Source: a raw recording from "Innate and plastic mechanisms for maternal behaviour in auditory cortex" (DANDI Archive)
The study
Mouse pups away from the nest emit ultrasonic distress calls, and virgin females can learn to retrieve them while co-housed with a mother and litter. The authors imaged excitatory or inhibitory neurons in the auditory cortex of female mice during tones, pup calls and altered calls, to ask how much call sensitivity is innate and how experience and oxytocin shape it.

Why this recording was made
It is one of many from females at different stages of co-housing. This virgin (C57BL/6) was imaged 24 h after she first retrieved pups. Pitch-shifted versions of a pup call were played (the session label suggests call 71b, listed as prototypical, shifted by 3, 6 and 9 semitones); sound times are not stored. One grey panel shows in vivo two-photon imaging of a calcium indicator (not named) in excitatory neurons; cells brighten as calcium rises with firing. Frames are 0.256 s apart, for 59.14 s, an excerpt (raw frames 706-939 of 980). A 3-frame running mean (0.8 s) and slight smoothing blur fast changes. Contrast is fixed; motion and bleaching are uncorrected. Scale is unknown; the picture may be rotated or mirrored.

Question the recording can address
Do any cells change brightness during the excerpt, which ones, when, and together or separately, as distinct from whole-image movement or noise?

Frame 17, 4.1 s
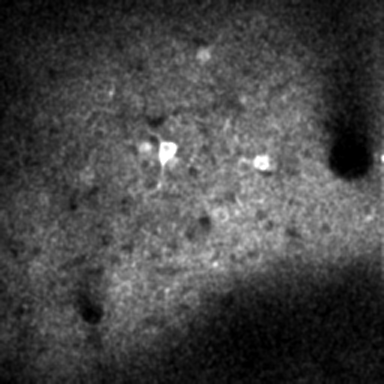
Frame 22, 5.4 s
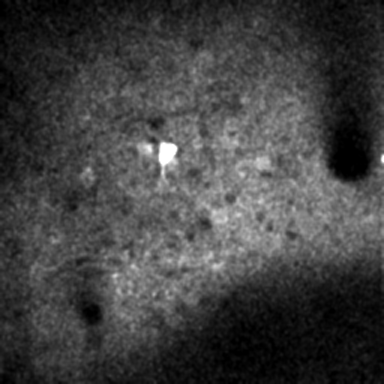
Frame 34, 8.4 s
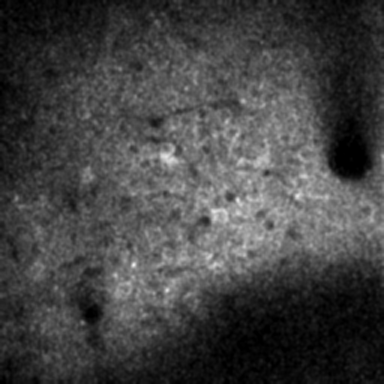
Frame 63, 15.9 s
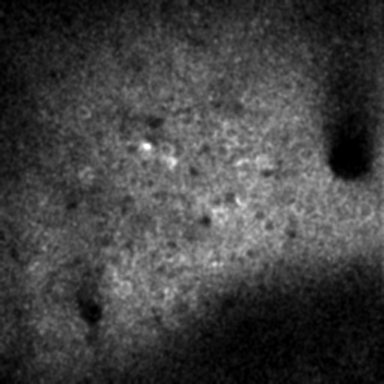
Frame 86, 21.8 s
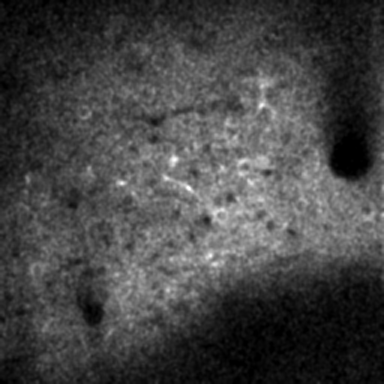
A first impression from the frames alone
One excitatory neuron flares six times, about every ten seconds, with very unequal size. Seen: the same soma brightens near 4, 14.5, 24.5, 35, 45 and 55.5 s. It is moderate first, very strong near 15 and 25 s, then much weaker at the last three. Most of the field stays dim each time. Inference: the regular spacing suggests a repeated call, and the size differences suggest pitch tuning, adaptation or trial variability. A cell that answers every event with graded strength would be a broadly tuned call cell, which bears directly on the study. The alternatives are a slow intrinsic rhythm, or a scanner or door cue on the same schedule.

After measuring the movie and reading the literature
One cell answers a ten-second trial clock
A single auditory-cortex neuron brightened in six of six successive ten-second slots by unequal amounts, and probably the same neuron, filmed again in a later session, brightened on the same schedule in five of six slots, so it seems to follow the trial schedule, although the sound times that would prove this are missing.

Sound times, sound order and silent trials are missing, so sound drive and pitch tuning remain inferences. What is seen is this.

In a virgin mouse imaged a day after she first retrieved pups, a small soma beside a teardrop-shaped neuron brightened in six of six successive slots, peaking at 4.9, 14.9, 25.1, 35.3, 45.8 and 56.3 s, each 8 to 24 times quiet noise. Image shift was at most 1.2 px and no frames repeat. The neighbour is not leaking in: the soma was flat at the neighbour's 40.7 s flare and active at 25 s without it. A 0.8 s running mean cannot create ten-second spacing.

Half-rises lie at raw frames 723, 763, 803, 843, 883 and 925. None of 10,000 random event sets was as regular, p < 0.006 after correction for 60 regions. In a 48 h session the field is recognisable, and a soma at the predicted place answers five of six slots at the same phase. It missed slot 720 and flared once off the clock. In each session this was the only one of 60 regions to answer nearly every slot. In another mouse, NV32, field brightness rose in six of six slots. A shared absolute phase argues against a free-running rhythm and points to a 40-frame (10.24 s) trial schedule. A non-auditory trial cue is not excluded.

Evidence against a general clock: four of the five other movies do not show it clearly in field brightness, one mouse (NV37) fits best at another phase, and pooled onsets in this movie favour 33.5 frames. The claim therefore covers one cell, probably seen twice, not the population.

Sizes are unequal: 1.24, 1.53, at least 1.53, 0.77, 0.53 and 0.92, the first three partly clipped. Their order across days gives rho 0.60 over six slots (p = 0.12); 0.90 if the missed slot is dropped, but 0.30 if the most clipped slot is dropped from those with all others kept. A four-sound cycle gained no support. Pitch tuning is thus not shown. Trial-by-trial variability is well known (PMC12685297).

The nearest opened paper, PMC9347310, shows stable complex-sound responses in identified neurons across days. What is left is one example after maternal experience and an image-derived trial schedule. The source paper could not be opened. All 24 slots, unclipped, with the sound order, would decide the rest.

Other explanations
1. Intrinsic 10 s rhythm, about 4%. For: one cell, regular. Against: 5 of 6 flares at 48 h fall on the same absolute phase, and NV32 shows it in 6 of 6 slots.

2. Non-auditory cue or arousal on the trial schedule, about 15%. For: no sound log, no silent trials. Against, weakly: only 1 of 60 regions answers nearly every slot, with graded size; shifts are tiny. No test available can exclude it.

3. Bleed-through or field brightness, about 1%. Against: A flat at B's 40.7 s flare, A active at 25 s without B, and B's site at most 0.20 at 48 h. The field may add a few hundredths.

4. Motion, focus, repeats, running mean or excerpting as the cause of the flares, about 1%. Against: checks. Clipping does distort the three largest sizes, and this excerpt cannot show whether A answers the other 18 or so slots.

5. The 48 h cell is a different cell, about 15%. For: depth differs or may differ ('new R3'), B is not seen, the match is good to a few pixels only. Against: position, shape and clock agree.

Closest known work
Nearest opened: PMC9347310 (passages). Same: identified layer 2/3 excitatory auditory neurons imaged by two-photon across days, with complex-sound responses more stable than tone responses. Differs: awake mice, environmental and other-species sounds, no maternal experience in the passages read. Left as new: one probable same-cell example in a newly maternal virgin and a 40-frame schedule read from the images.

Others:
- PMC12685297 (passages): high trial-by-trial variability to repeated sounds; could explain unequal sizes. Differs: work on co-tuned ensembles with holographic stimulation.
- PMC5830453 (passages): sparse, varied responses even in neighbours; cites more reliable call responses in mothers. Differs: electrophysiology and genetic tagging.
- PMC8387235 (passages): call responses grow in co-housed virgins. Differs: photometry and units.
- PMC13321355 (passages): introduction cites time-locked call responses in mothers and experienced virgins.
- PMC7677212 (source; not openable).

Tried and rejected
- Pooled onset periodicity, 60 regions: best 33.5 frames in the main movie, not 40. Against a population clock.
- Field brightness by phase: phase 0 ranks 5th of 40 (main), 13th (48 h), 9th (NV37), 2nd (NV32, tone movie, EV23). Only NV32 is consistent in every slot, and NV37's best fit is period 40 at phase 12.
- Reliable-region count in the main movie: 1 to 2 near phase 0, but 1 each at two unrelated phases with a slightly different criterion.
- Four-sound cycle: lags 1 to 5 give 0.30, 0.21, 0.38, 0.31, 0.15; no support.
- Size profile across days: depends on which slot is dropped (0.90, 0.60, 0.30; ring 0.26).
- Bleed-through: rejected.
- Same cell in the baseline tone movie: different field, not testable.
- The last line of a check, on NV37, used the wrong phase (32 instead of 12) and is not used.

